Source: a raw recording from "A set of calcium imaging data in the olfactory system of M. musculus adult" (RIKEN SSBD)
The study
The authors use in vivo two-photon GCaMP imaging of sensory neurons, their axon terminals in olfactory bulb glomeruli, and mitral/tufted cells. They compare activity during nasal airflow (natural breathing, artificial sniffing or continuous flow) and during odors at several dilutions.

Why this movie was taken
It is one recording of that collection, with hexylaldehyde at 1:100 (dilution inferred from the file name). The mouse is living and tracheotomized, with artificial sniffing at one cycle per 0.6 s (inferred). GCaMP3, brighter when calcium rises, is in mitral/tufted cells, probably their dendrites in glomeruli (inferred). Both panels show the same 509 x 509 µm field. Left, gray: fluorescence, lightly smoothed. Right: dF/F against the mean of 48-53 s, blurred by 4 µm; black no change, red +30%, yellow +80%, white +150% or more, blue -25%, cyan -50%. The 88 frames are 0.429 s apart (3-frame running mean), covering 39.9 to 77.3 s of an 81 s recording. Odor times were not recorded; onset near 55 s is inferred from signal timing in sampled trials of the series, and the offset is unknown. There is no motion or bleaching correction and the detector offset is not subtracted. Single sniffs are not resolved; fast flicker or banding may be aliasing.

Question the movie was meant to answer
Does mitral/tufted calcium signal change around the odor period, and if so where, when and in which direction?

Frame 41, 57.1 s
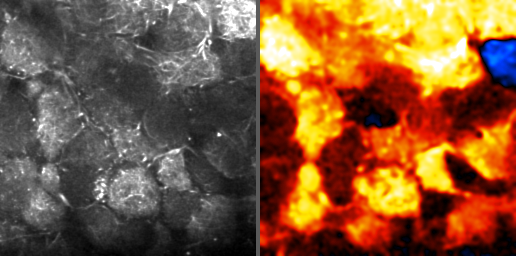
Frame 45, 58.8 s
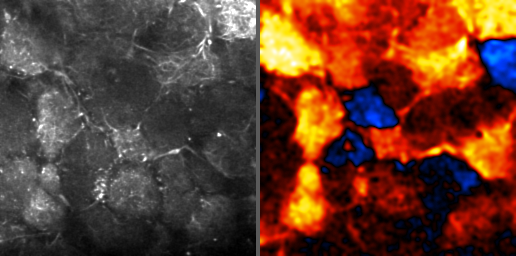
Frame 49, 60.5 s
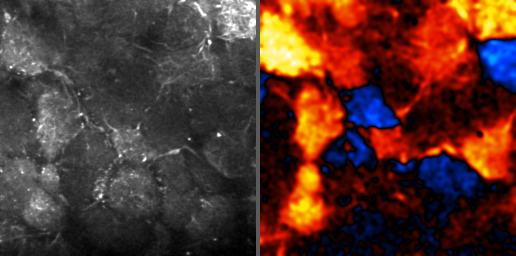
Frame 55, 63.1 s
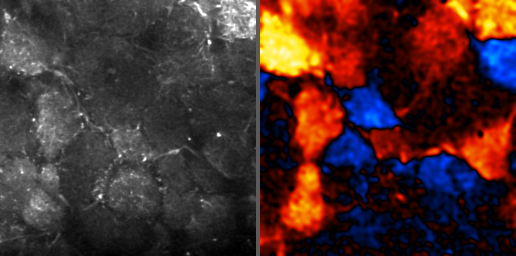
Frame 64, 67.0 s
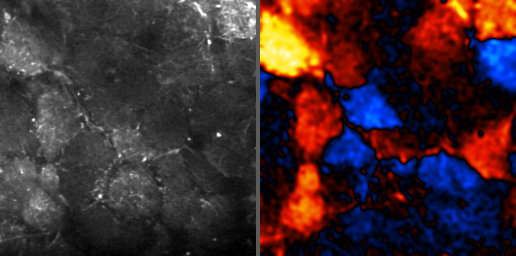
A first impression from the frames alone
Central suppression outlasts the inferred odor offset by about 10 s without recovering. Seen: the patch is first weakly excited, dips by 57.1 s, is clearly below reference by 58.0 s and near -20% at 63 s, and remains near -24% at 77.3 s. The upper-right suppressed domain recovers over the same period. Inference: a recurrent inhibitory effect tied to excited neighbours should have eased, since most neighbours fell near 67.5 s. Long-lasting sensory adaptation, slow neuromodulation, persistent intracellular hyperpolarizing currents, or an acidification effect on the GFP-based indicator remain possible. The patch may hold a memory of the odor lasting many sniffs.

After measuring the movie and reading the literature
Smell-silenced glomerulus stays dim after odor ends
After about 12 seconds of a strong odor, one whole glomerulus in the mouse smell center stayed dim for at least 10 seconds and lost the rhythm that matches the sniffing, in all three trials, while a few nearby glomeruli show that the rhythm went on; tired sensory input is the likeliest cause but was not tested.

What could not be tested comes first: no blank, air-only, lower-dilution or sensory-axon movie was available, and all three trials seem to come from one field in one mouse. Cause is therefore inference.

What is seen is solid for one glomerulus in 3 of 3 trials. At odor onset the central tuft of mitral/tufted dendrites brightens by 54-87%, collapses within two seconds, passes below baseline and stays there. Excited neighbors drop and an OFF-responding glomerulus lights up near 67.5 s, the likely offset. The central tuft does not return: it is at -33, -27 and -31% at 77.3 s with slopes near zero, while the upper-right suppressed glomerulus climbs from about -35% to -3% in the main movie and part of the way in the others. Resting brightness is the same in each trial, so it recovers at some time. The reader's description holds, except that onset excitation is not weak.

It is not drift, focus or bleaching: shift is at most 0.6 px, bright puncta keep their contrast (0.99), and the patch's fine texture falls to 0.31.

A 0.6 s sniff should fold to 0.66 Hz here, and before odor the patch has a peak there. Its amplitude goes from 1.01 to 0.08 during odor and 0.08 afterward. The upper-right glomerulus regains the rhythm (1.16) and the OFF glomerulus gains it (2.54), so sniffing continued.

A field-wide count narrowed my first reading. Of 11 regions with an onset transient and little late-odor signal, only 5 end below -8%; 5 return near baseline and one ends at +36% with its rhythm intact. So a transient alone does not predict failure to recover. Of 15 rhythmic regions, 5 lost more than 70% of the rhythm and 4 of those stay low. Among transient regions, 4 of the 5 that stay low had been rhythmic, and none of the 5 that returned near baseline had. This post hoc pattern fits the loss of a tonic airflow-linked signal, with one region that stays low without a prior rhythm counting against it.

I favor adapted or blocked sensory input (50%). Long-lasting inhibition is the main rival (30%): it would look the same, and two active glomeruli lie near patches that stay low. An odor 'memory' is not separately supported.

The nearest paper opened, PMC4585128, shows peripheral habituation lasting minutes; PMC8059884 shows suppressed calcium going with reduced glutamate. What may be new is the selective loss of the sniff-linked resting signal after odor. The probable source, Iwata et al. 2017, could not be read, and Lecoq 2009 was closed, so novelty is provisional.

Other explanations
Long-lasting lateral or feedforward inhibition or slow modulation specific to some glomeruli: 30%. For: also removes rhythm; the OFF glomerulus and the region at y 216, x 209 are active after offset (+42, +36%) and lie near the patches that stay low, and upper-left stays at +33%. Against: the central patch gets no relief when most excited neighbors fall at 67.5 s.
Intrinsic after-hyperpolarization of M/T cells: 9%. Against: regions with larger onset peaks (+165, +161%) end at -7 and +1%.
Acidification quenching GCaMP3: 4%. Should scale the rhythm by about a third, not to under a tenth; not directly tested (no calcium-insensitive label).
Bleaching, focus or drift: 3%. F0 returns, puncta unchanged, neighbors change in opposite directions.
Airflow stopped at offset: 2%. Rhythm present after odor in upper-right and OFF glomeruli.
An active 'memory' of the odor: 2%; no test here separates it from adaptation or inhibition.

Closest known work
Nearest: PMC4585128 (passages read): 30 s odor depresses later glomerular odor responses for minutes, recovered by 6 min, with nerve stimulation unaffected, hence peripheral. Differs: measures odor responses, not the resting or airflow-linked signal.
PMC8059884 (passages read): adapting, suppressed (7.2%) and biphasic (3.5%) glutamate signals; suppressed M/T calcium goes with falling glutamate. Differs: 2-4 s odors; no 10 s hold or rhythm loss in passages read.
PMC13116878 (passages read): airflow contributes to basal glomerular activity, permitting graded decreases. Differs: minutes-scale maps in awake mice.
PMC11908152 (passages read): M/T suppression at high concentration explained by inhibition, supporting the main rival.
PMC3578271: inhibited and OFF juxtaglomerular cells. PMC3610170: habituating M/T responses. Both passages only.
Not available: PMC6666444, Lecoq 2009 and PMC7406285.
Left as possibly new: in selected glomeruli the sniff-linked resting signal is also missing for at least 10 s after odor.

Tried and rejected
Rejected as causes: drift, focus, bleaching, saturation; airflow stopping at offset; slow recovery hidden by noise (slopes +0.0019, +0.0023, +0.0009 per s).
Rejected claim of my own: 'glomeruli with an onset transient fail to recover and one without it recovers'. The field-wide count gives 5 of 11.
Could processing produce it? The dF/F panel's reference and colors cannot, because the result was measured in gray. Clipping and gamma change the size (-24 vs -33%) but not the course. The 3-frame mean passes only 0.19 of a 0.66 Hz signal, equally before and after, so amplitudes are understated but not selectively lost; the rhythm's identity as sniffing is inferred from the alias frequency. The excerpt stops at 77.3 s, so recovery after that is unseen. The extra step at 67.5 s (about -30 to -34%) may be scattered light lost from neighbors (inference). Single-plane imaging cannot exclude a small axial shift, but puncta argue against it.

